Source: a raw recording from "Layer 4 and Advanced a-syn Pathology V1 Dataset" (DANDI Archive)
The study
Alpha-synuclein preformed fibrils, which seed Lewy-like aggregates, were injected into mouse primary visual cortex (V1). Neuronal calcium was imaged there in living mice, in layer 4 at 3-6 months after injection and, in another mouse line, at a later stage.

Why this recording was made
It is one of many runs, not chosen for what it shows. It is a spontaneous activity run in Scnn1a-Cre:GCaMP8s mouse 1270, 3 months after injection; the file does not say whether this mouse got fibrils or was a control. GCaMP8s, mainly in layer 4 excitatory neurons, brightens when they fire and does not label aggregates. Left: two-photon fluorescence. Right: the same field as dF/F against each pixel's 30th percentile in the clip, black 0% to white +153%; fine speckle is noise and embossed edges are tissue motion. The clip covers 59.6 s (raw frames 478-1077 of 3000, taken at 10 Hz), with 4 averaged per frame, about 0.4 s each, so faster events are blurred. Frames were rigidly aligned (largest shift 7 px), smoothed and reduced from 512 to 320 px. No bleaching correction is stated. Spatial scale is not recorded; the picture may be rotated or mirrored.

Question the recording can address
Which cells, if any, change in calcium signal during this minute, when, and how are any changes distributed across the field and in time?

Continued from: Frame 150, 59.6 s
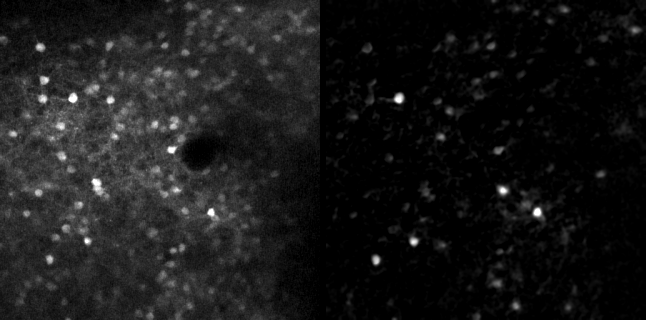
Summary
Layer 4 excitatory neurons receive thalamic input, excite one another and are restrained by inhibition. GCaMP8s reports their spiking through calcium. Here, somatic activity stayed sparse, with membership changing every few seconds. Two somata were strongly raised at 0 s, and others took over from 4.8 s. From 6.8 to about 12.4 s the brain was displaced, probably because the mouse moved, and diffuse dF/F rose across most of the field, to about 14% at 11.2 s. It fell once the tissue settled: raw neuropil fluorescence was about 22% lower at 14.4–15.2 s than at 12.4–13.2 s. A cluster near the field margin rose together at 13.2–13.6 s, was strongest around 19.6–20.4 s and was faint by 24.8 s. Separated neurons overlapped at 28.4–29.2 s, and a local set near the vessel was active around 34.4 s. At 37.6 s one neuron brightened with its processes and kept its soma bright for over four seconds; two neighbours joined it at 38.0 s and fired together again at 40.0 s. Others held plateaus from about 44 to 47.6 s, and a new set was strong at 57.6–59.6 s. Multi-second plateaus probably reflect repeated spiking. Overlaps may reflect thalamic or recurrent drive, but chance timing remains possible for most.

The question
The movie answers this largely. Calcium changes in a scattered minority of layer 4 neurons at any moment. In traces not corrected for neuropil, about 75 somata exceeded 60% dF/F at some time, but typically 7 at once and at most 16 (34.8 s), and none at 14.4–15.2 s. Such episodes lasted a median of about 1.2 s, some over 8 s. After neuropil subtraction, correlations between cells were near zero (about 0.01–0.07) at every distance, so active sets are mixed across the field, including beyond the vessel; the margin cluster is the clear exception. No network-wide somatic burst occurred; the only field-wide change was diffuse. The drop by 15 s probably reflects neuropil activity, since somatic contrast and sharpness barely changed; the rise came during movement, so an axial shift may contribute. In other V1 recordings, neuropil is likewise more coherent across the field than somata (PMC5519560). Averaging hides spike times, and small or axial shifts make weak gains uncertain, notably at 6.8–12.4 s and near 22 and 50 s. With treatment unknown and aggregates unlabelled, it cannot show an effect of pathology.

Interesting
First, processes lost signal before their somata at 22.4–24.8, 38.0–39.2, 40.0–42.0 and 51.2–52.4 s. Thin dendrites may clear calcium faster, or backpropagation may weaken during a train. I am moderately confident, since repetition argues against chance, but focal loss could mimic it. Fast volumetric imaging with simultaneous patch recording would test it.

Second, the margin cluster may be a subnetwork with shared input. Its five measured cells correlated at a mean of 0.79 after neuropil subtraction, above all of 2,000 time-shifted controls (maximum 0.66), and they stayed positively correlated outside 13–25 s. Confidence is good that they co-vary in this minute, and low to moderate that they are coupled. Correlations over all 3000 frames would test recurrence; holographic stimulation would test local coupling.

Third, the diffuse rise and fall around the movement at 6.8–12.4 s may be an arousal effect on layer 4 dendrites and axons. Confidence is moderate for the fall and low for the rise, because behaviour was not recorded here and the plane may have moved. Running speed and pupil recording with a calcium-independent label would separate these. If treatment were known, the same test would matter for pathology: fibril-seeded mice elsewhere showed higher correlations during whisking but not at rest (PMC8643497).

